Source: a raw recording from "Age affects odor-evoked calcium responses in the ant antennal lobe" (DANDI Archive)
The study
The authors image calcium in the antennal lobe of living clonal raider ants (Ooceraea biroi) of about two weeks (nurse-like) or two months (forager-like), and ask whether odour coding differs with age. Ants receive five general odorants, two alarm pheromones or paraffin oil solvent.

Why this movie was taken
It is one of many recordings across ants, odours and two concentrations (3% and 48%), not chosen for what it shows. An 18-day-old clonal line B worker receives 48% 4-methyl-3-heptanol (alarm pheromone), triggered from 2.4 to 7.4 s. Orco-positive olfactory sensory axons in the glomeruli express GCaMP6s (brighter when calcium rises). Two-photon, right lobe; up is lateral, right anterior by the caption, though the picture may be rotated or mirrored. Top row: mean of 4 planes 25-70 µm deep; bottom: 4 planes 85-130 µm deep, with separate contrast. Left: fluorescence; right: dF/F against the first 3 volumes (dark grey no change, brighter a rise, black a fall). 40 volumes, 1.21 s apart, 0 to 47.18 s; 0.385 µm per pixel. Only 8 of 33 planes are used, so some glomeruli are missed. Planes were aligned in x and y only: depth shifts can cause flicker or lobe-wide mottling, and bleaching slow dimming.

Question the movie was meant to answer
Does calcium in the lobe change around the odour pulse, and if so where, when and for how long?

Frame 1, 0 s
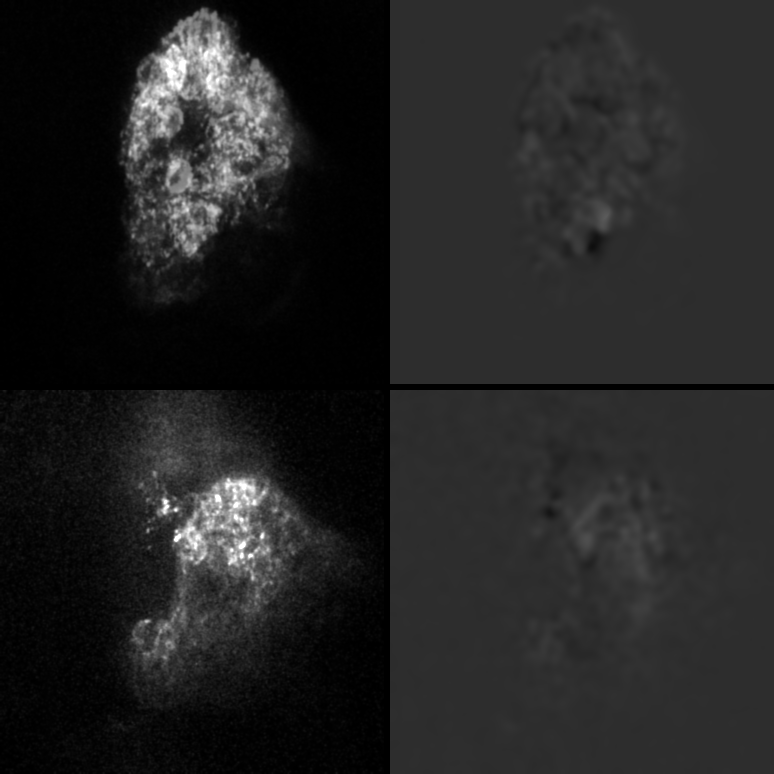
The antennal lobe is the ant's first olfactory relay. Sensory neurons in the antenna, mostly expressing one odorant receptor each alongside the co-receptor Orco, send axons here, and in insects axons sharing a receptor generally converge on one glomerulus, where they drive projection neurons and local interneurons. Clonal raider ants have about 500 glomeruli. When odour opens the receptor channels, spikes reach the terminals and calcium enters, so GCaMP6s reports the sensory input to each glomerulus, not the lobe's output. The coming 4-methyl-3-heptanol pulse asks which inputs detect this alarm pheromone; in earlier work on this species, alarm pheromones activated only a few glomeruli.

The lobe is now at pre-odour baseline. Resting GCaMP6s fluorescence outlines tightly packed glomeruli, some with brighter rims, around a dark core in the shallow planes that probably holds neurites lacking the sensor. Deeper, a dense cluster is joined by a thin strand, probably an axon bundle, to a small separate group of rounded glomeruli. Calcium is nearly uniform in dF/F. The exception is an adjacent bright and dark patch near the medial end of the shallow neuropil: tissue movement could produce this pairing, though spontaneous activity in one glomerulus remains possible.

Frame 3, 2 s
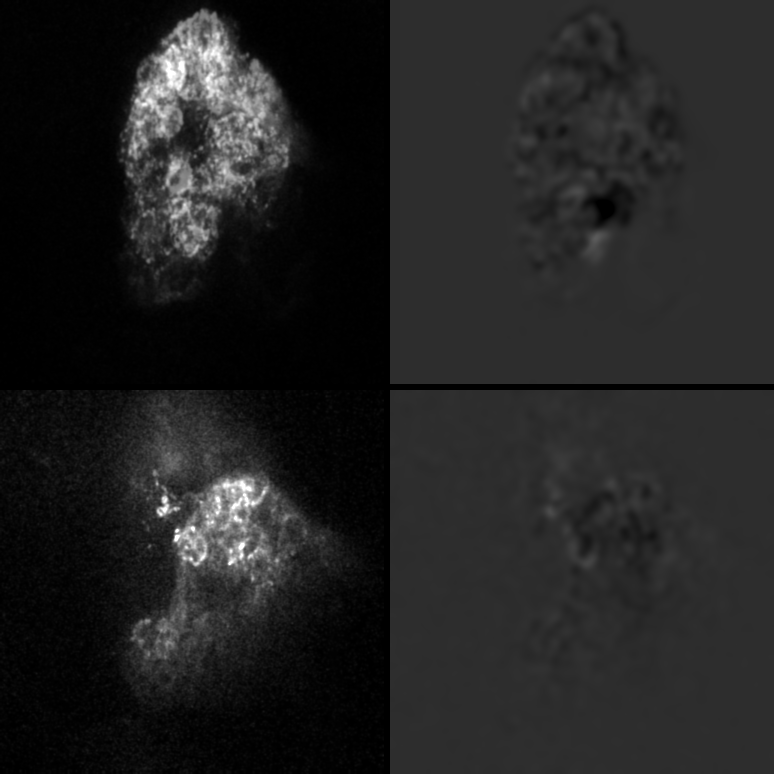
The sensory terminals are still effectively at baseline. The pulse is only being triggered as this volume is taken, and odour must still reach the antenna and open receptor channels before calcium can build up in the terminals. No glomerulus shows a convincing rise.

The paired patch at the medial end of the shallow neuropil has reversed: its more lateral part is now strongly dark and its medial edge bright. Since these three volumes are themselves the baseline, a fall here must be balanced by the earlier rises, so the dark patch does not show inhibition. Glomerular outlines have also changed in raw fluorescence: the rounded glomerulus beside the dark core has lost some of its crisp rim, while rims in the deep cluster have sharpened. Together these favour the brain shifting slightly, perhaps in depth, and weaken the case for spontaneous firing at that patch, although a brief calcium change there cannot be excluded.

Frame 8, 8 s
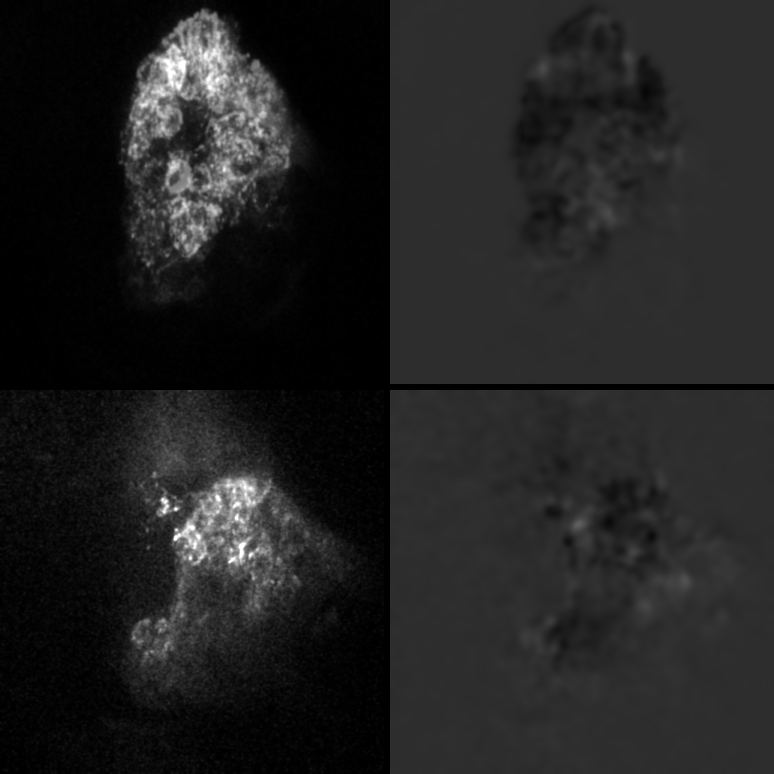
The alarm pheromone has now been delivered, and the sensory axons show no strong rise filling a whole glomerulus in these planes. One small patch is the exception: on the anteromedial flank of the main deep cluster, a short streak about 4 µm across starts to brighten at 7 s and by 8 s has roughly doubled its fluorescence. This could be late input to a small glomerulus. In other insects, however, terminals usually respond within about a second of odour arrival, and a patch in the lateral shallow neuropil brightens in the same two volumes, so the brain may simply have carried new tissue into the sampled depths. Other responders may lie in unsampled planes, or averaging four planes may dilute them.

The medial dark patch shrinks, shifts medially and is gone by 8 s, while the nearby neuropil margin changes outline, supporting tissue movement over suppressed firing. Beside it, the medial neuropil brightens faintly from about 6 s, where the tissue has been moving.

By 8 s dimming spans many unrelated glomeruli, especially in the lateral half of the shallow neuropil, and the deep cluster and small group are mottled as their outlines change. A depth shift, perhaps with bleaching, explains this better than widespread inhibition.

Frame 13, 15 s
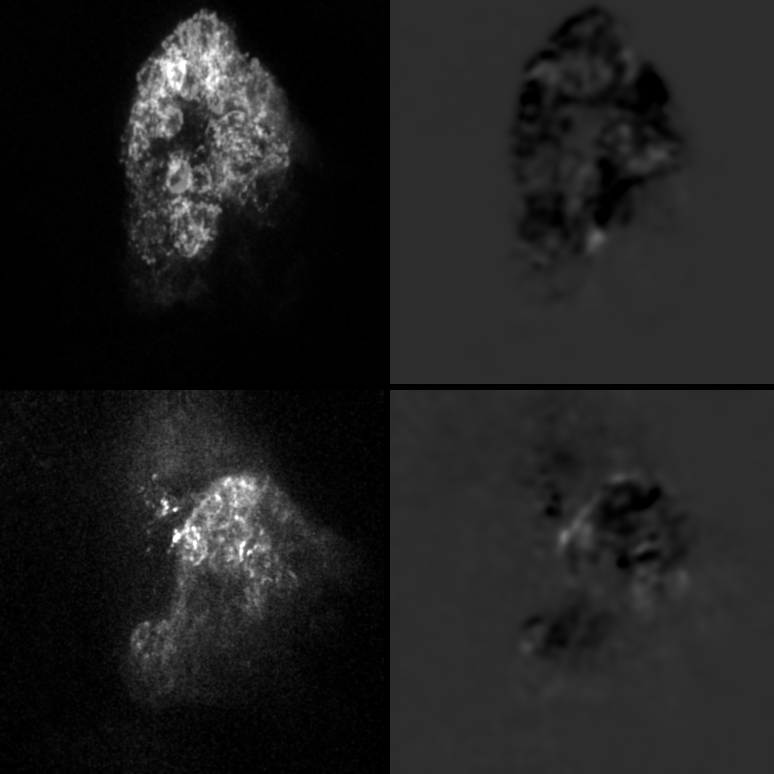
The sensory axons still show no rise filling a glomerulus, although the pulse ended at 7.4 s and GCaMP6s, which decays slowly, should still reveal recent strong firing. The small patch on the deep cluster's anteromedial flank does stay at about twice its baseline, so a weak, slow response there remains possible. A second spot, on the cluster's posterior edge, brightens by 20 to 30% between 11 and 15 s, but it starts only after the pulse. Both lie at margins, and they rise together with patches far away in the shallow neuropil, which favours movement. The faint medial rise persists unevenly to 13 s, but it is strongest at 10 s and changes shape between volumes without staying in one glomerulus.

By 15 s the brain has probably shifted abruptly, since between 13 and 15 s a dark band opens along the anteromedial margin with a bright spot at its medial end. There the neuropil edge has receded, and a small ring-shaped glomerulus has become clearer beside the rounded one. Deeper, the small group has lost its crisp rims, and paired bright and dark edges line the main cluster. Muscle contraction or haemolymph pumping could move the brain this way; the shallow glomeruli had already rearranged at least as much before the odour, so the pheromone need not have caused it. Lateral dimming persists, consistent with bleaching plus displacement.

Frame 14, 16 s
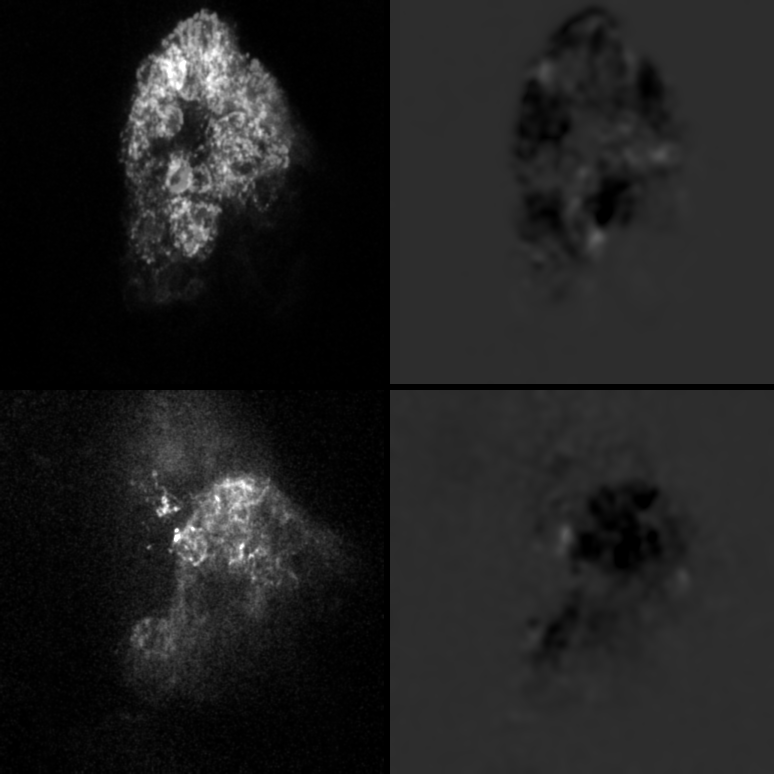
The deep sensory terminals now look dimmer together, but this is probably the brain still moving rather than their calcium falling. In one volume, the main deep cluster goes from paired bright and dark edges to dark across almost its whole width, and its raw fluorescence weakens as its internal outlines change. Meanwhile the small group regains some of its rounded rims, and the bright puncta just posterior to the cluster return close to baseline. Bleaching would not be this abrupt, nor would it spare neighbours, so part of the cluster has probably slipped out of the sampled depths. Local interneurons can suppress sensory terminals in other insects, so inhibition cannot be excluded, but the changed outlines argue against it.

The bright streak along the cluster's posterior edge shrinks to a small spot, as expected of a moving edge rather than a responding glomerulus. The patch on the cluster's anteromedial flank weakens in the same volume but stays well above baseline. In the shallow neuropil, the anteromedial dark patch and its bright medial spot persist, so the displacement there has not reversed. No new pheromone response appears.

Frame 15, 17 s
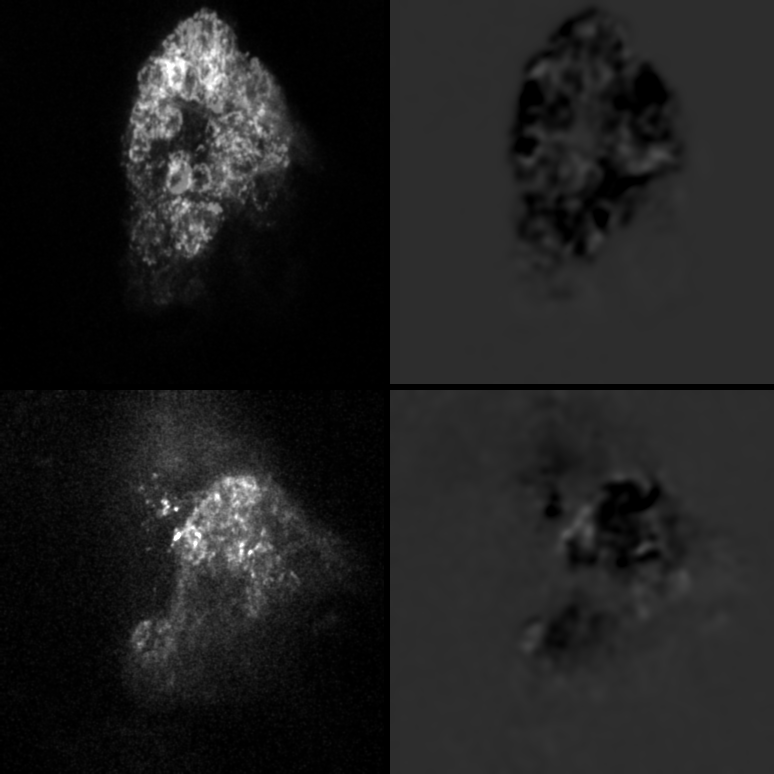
The brain is still moving, now displacing the whole sampled lobe, and no further glomerulus stands out as a late pheromone response. In the shallow neuropil, sensory terminals of many glomeruli turn into a mosaic of dark and bright patches within one volume, while rims in the lateral half and the small ring-shaped glomerulus beside the dark core look crisper. Sharper outlines alongside lower signal suggest that different depths of the same glomeruli are being sampled, rather than that their axons have been inhibited together. The anteromedial dark patch stretches into a narrow wedge along the neuropil edge, with a bright strip beside it, as expected if that margin has shifted.

Deeper, the cluster's posterior part brightens again while its lateral part stays dark, so its total fluorescence hardly changes, and the small group regains its rims as the nearby puncta dim. Signal moving from one part of the cluster to another fits a tilt or depth shift better than release from inhibition, although a small calcium signal could be hidden beneath the movement.

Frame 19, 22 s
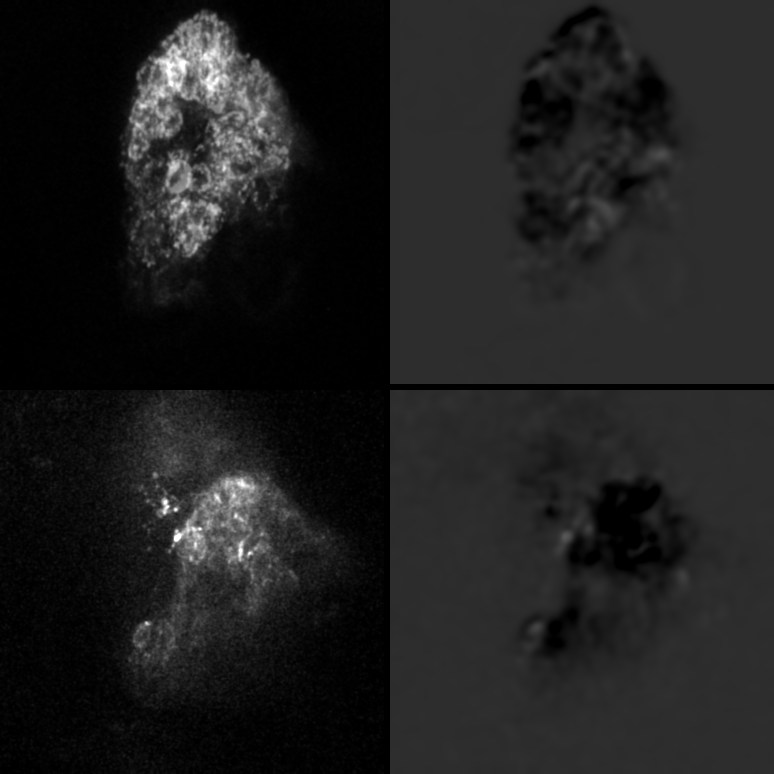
The deep planes remain displaced, and about 15 s after the pheromone pulse ended no glomerulus shows a distinct new input. In the deep cluster, the sensory terminals dim further from 18 s and stay dark across most of the cluster through 22 s. Displacement fits this better than inhibition: in raw fluorescence the cluster's packed glomerular texture thins to a few bright strands and a sharper lateral rim, whereas inhibition should dim the same outlines. One glomerulus in the small group also becomes a crisper ring while its neighbour fades, as if cut at a different depth. The bright patch on the cluster's flank is weaker than at 15 s, and the spot on its posterior edge, after a second peak near 19 s, is declining, so neither has grown into a lasting response.

The shallow pattern departs furthest from its starting outlines at 17 to 19 s and has begun to return by 22 s. In the medial glomeruli, dark patches come and go between volumes, then give way to a diffuse brightening at 22 s. That abrupt reversal, following no single glomerulus, looks more like movement than calcium entry. The bright strip by the anteromedial wedge persists, probably as a displaced margin.

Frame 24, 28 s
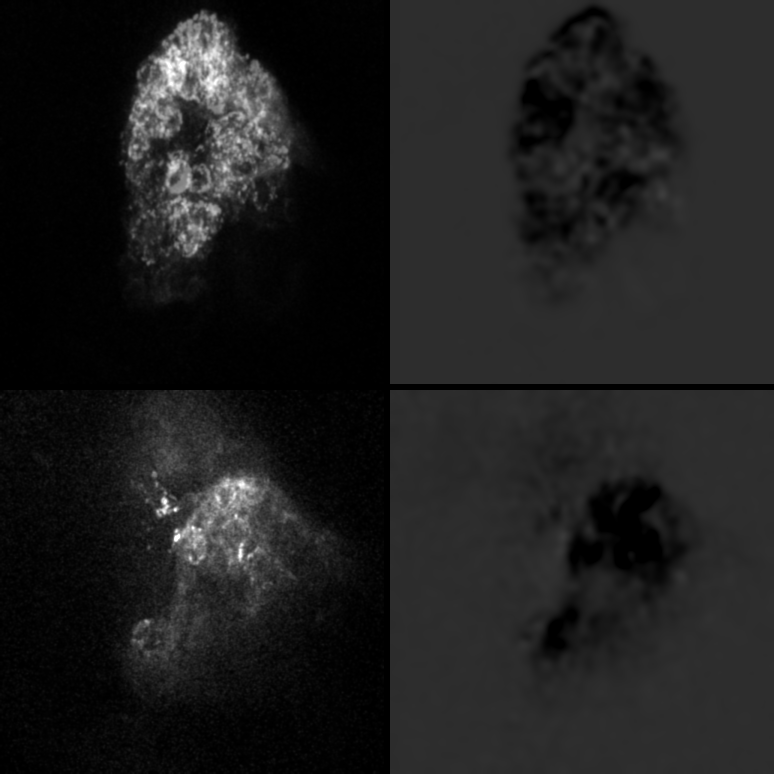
The deep part of the lobe stays displaced while the shallow glomeruli have largely regained their starting pattern, and the sensory terminals show no new pheromone response about 20 s after the pulse. The diffuse brightening of the shallow medial glomeruli holds to 23 s, drops at 24 s, partly returns as changing rings and patches by 27 s, and has nearly gone at 28 s. The bright rim in the deep small group follows a similar course, and so does the patch on the deep cluster's flank: it dips at 23 to 24 s, brightens again at 25 to 27 s and falls at 28 s. Glomeruli this far apart fading and recovering together suggests one shared movement of the brain, perhaps haemolymph pumping or muscle activity, although common input cannot be excluded. It also makes the flank patch less convincing as an odour response.

Most of the deep cluster and the posterior shallow glomeruli stay dark throughout. Such steady dimming fits a lasting depth shift plus bleaching better than odour-driven inhibition. The bright strip by the anteromedial wedge has faded to a trace as the wedge broadens, so that margin is still moving.

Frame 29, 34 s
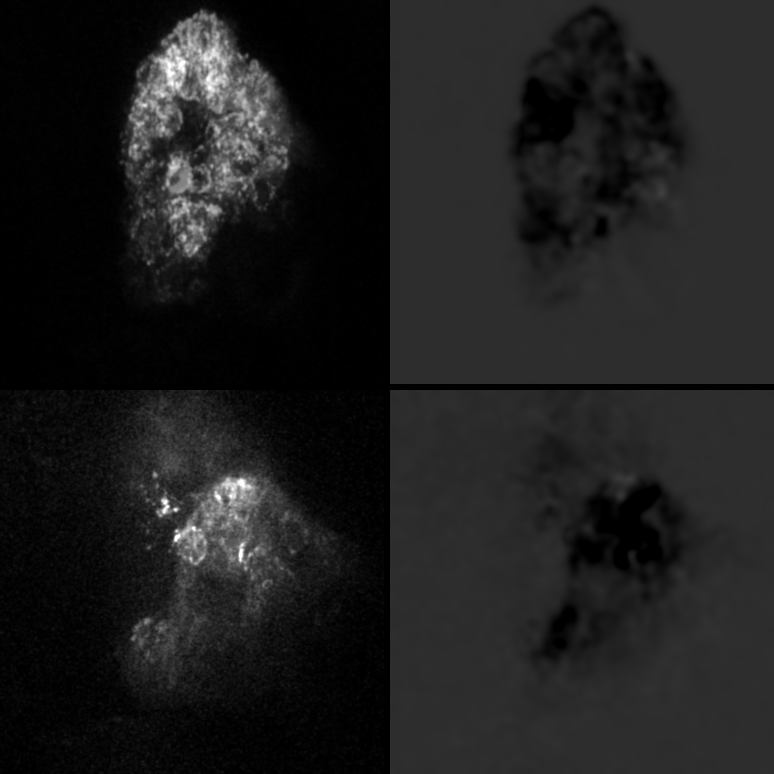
The brain is still shifting, and the sensory terminals show no late pheromone response up to 27 s after the pulse. At the anteromedial margin of the shallow neuropil, a bright patch appears beside the dark wedge at 29 s, narrows to a streak at 30 s and is largely gone by 31 s. By 34 s a compact dark spot lies in nearly the same place. Such a quick reversal along an edge fits tissue moving in and out of the sampled depths better than calcium entering and leaving one glomerulus; the margin itself hardly moves sideways. A faint spot farther anterior grows slowly, from about a quarter above its starting fluorescence at 22 s to half above it by 34 s. Weak activity there remains possible, but so steady a climb also fits a rim drifting into focus.

In the deep small group, one glomerulus is a clear ring at 28 and 30 s but blurs at 29 s and again by 33 s, while a posterior glomerulus of the main cluster shows as a sharp ring by 34 s, suggesting continuing small depth changes. The main cluster and posterior shallow glomeruli remain dim, so the deep displacement, with some bleaching, has not reversed.

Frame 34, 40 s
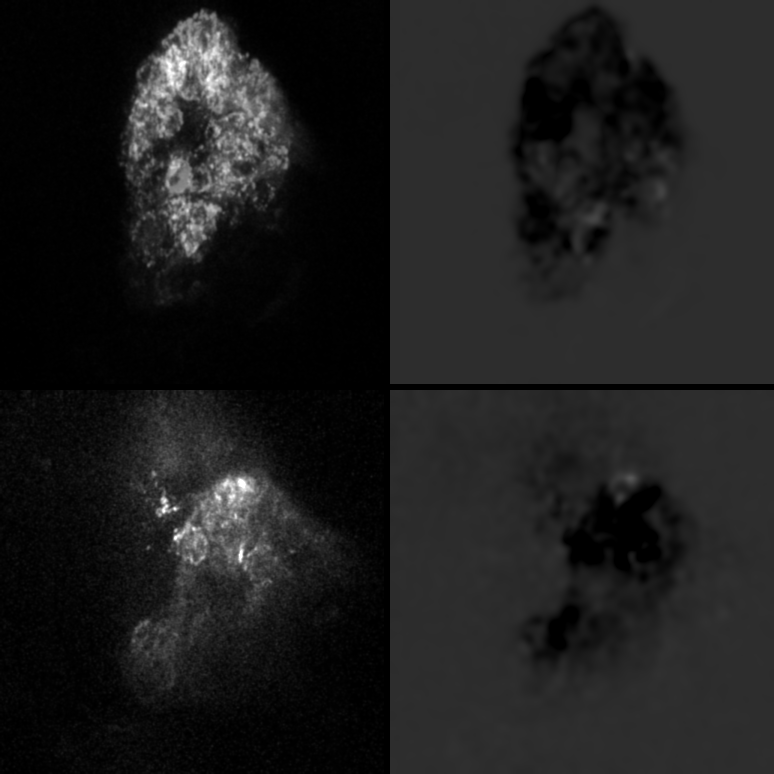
The brain is probably still moving in and out of the sampled depths, and the sensory terminals show no convincing pheromone response up to about 33 s after the pulse. At the anteromedial margin of the shallow neuropil, the compact dark spot spreads into a wedge at 35 to 36 s, shrinks at 38 s and is largest at 39 s. By 40 s bright streaks have replaced much of it. Sensory axons would be unlikely to swing this far below and above baseline within one volume, so repeated tissue movement, perhaps from haemolymph pumping or muscle, fits better; volumes 1.2 s apart are too sparse to give its rhythm.

The faint anterior spot keeps growing, to about 70% above its starting fluorescence by 40 s. A small bright patch has also appeared on the deep cluster's lateral rim: it stands out from 35 s and is strongest at 39 s. Both lie at margins and begin long after the pulse, so displacement is likely, though weak spontaneous activity remains possible. The small group now shows two adjoining rings, consistent with a changed depth, while the main deep cluster stays dim.

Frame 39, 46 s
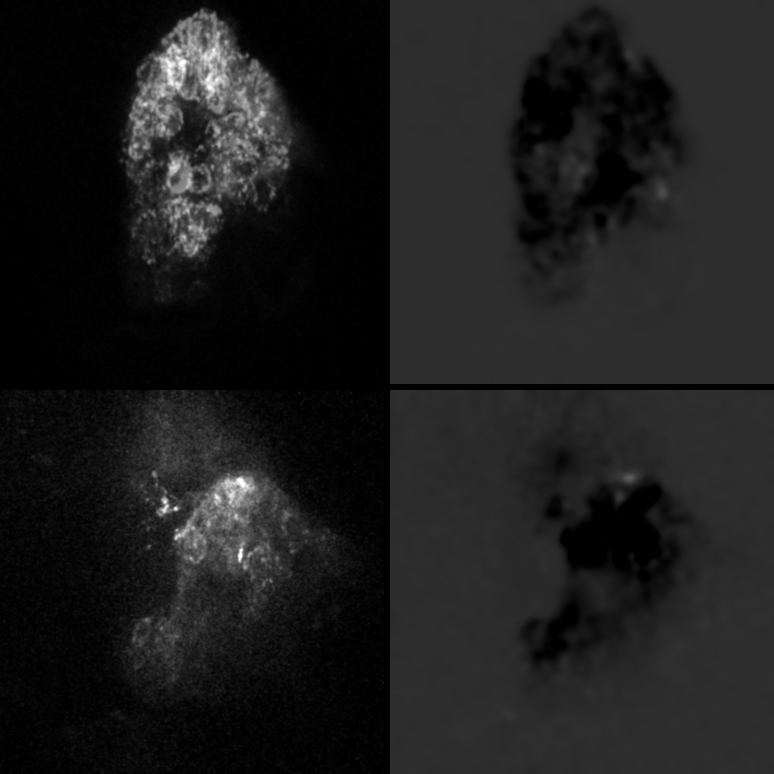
The brain is still moving in repeated jerks, and the sensory terminals show no convincing pheromone response up to about 39 s after the pulse. In the anteromedial shallow neuropil, dimming spreads across several neighbouring glomeruli by 42 s, retreats to a small spot at 44 s and returns at 45 to 46 s. The main deep cluster follows, darkening more completely at 42 s, opening slightly at 44 s and filling again at 45 s. This shared timing suggests one force moving the whole lobe, perhaps haemolymph pumping or muscle, although common inhibition of the terminals cannot be excluded.

Changing outlines favour movement in depth: as the signal falls by 46 s, the small ring-shaped glomerulus beside the dark core becomes crisper, while the deep small group loses one of its two rings. The patch on the deep lateral rim takes part in the swings, weakening at 45 s, when the cluster is darkest, and returning at 46 s, as a moving edge would. The anterior spot instead stays bright and is now about twice its starting fluorescence. It still lies at a margin and has grown steadily since about 20 s, so drift is likelier than delayed odour input, but weak ongoing activity remains possible.

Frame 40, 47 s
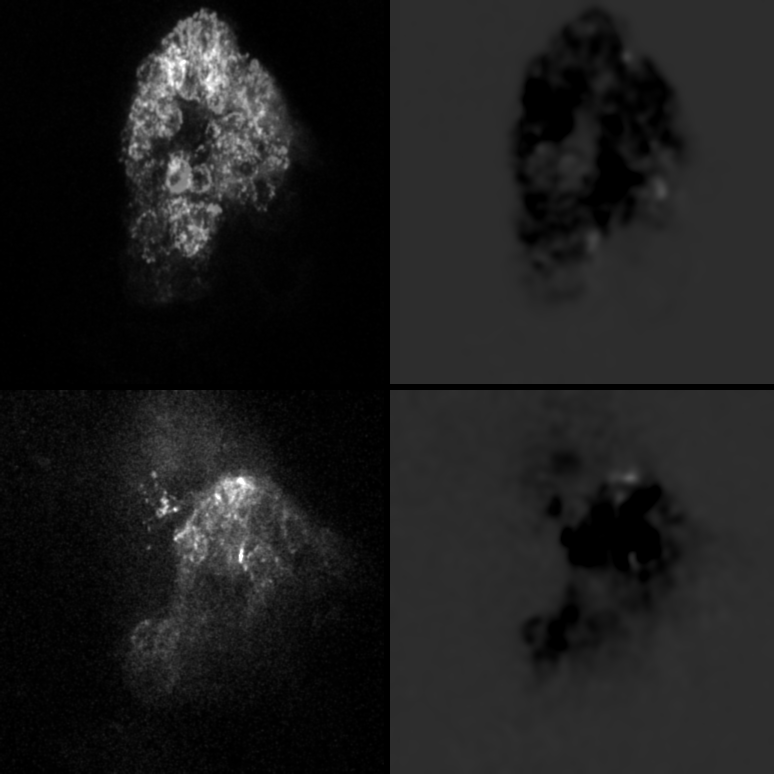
The sensory terminals end the recording without a convincing alarm-pheromone response, about 40 s after the pulse, while the deep part of the lobe remains displaced and the brain makes one more small shift. At the anteromedial edge of the shallow neuropil, a bright spot strengthens within one volume beside glomeruli that stay dark, much like the earlier edge reversals. In the deep cluster, a thin bright curve shows inside the dark area, and the small group's outlines blur into one broader ring. Such partial contours suggest glomeruli sampled at a slightly different depth rather than calcium filling whole terminals.

The anterior spot and the deep lateral rim are bright, so weak ongoing activity there cannot be excluded. Overall, these planes reveal no clear odour-locked input: the small deep patch that brightened at 7 to 8 s has long returned to baseline and rose and fell with distant tissue. Movement, plane averaging and unsampled depths could hide a small response. Excised antennae of this species do respond electrically to 4-methyl-3-heptanol (PMC9941220), so the ant may well have detected the pheromone.

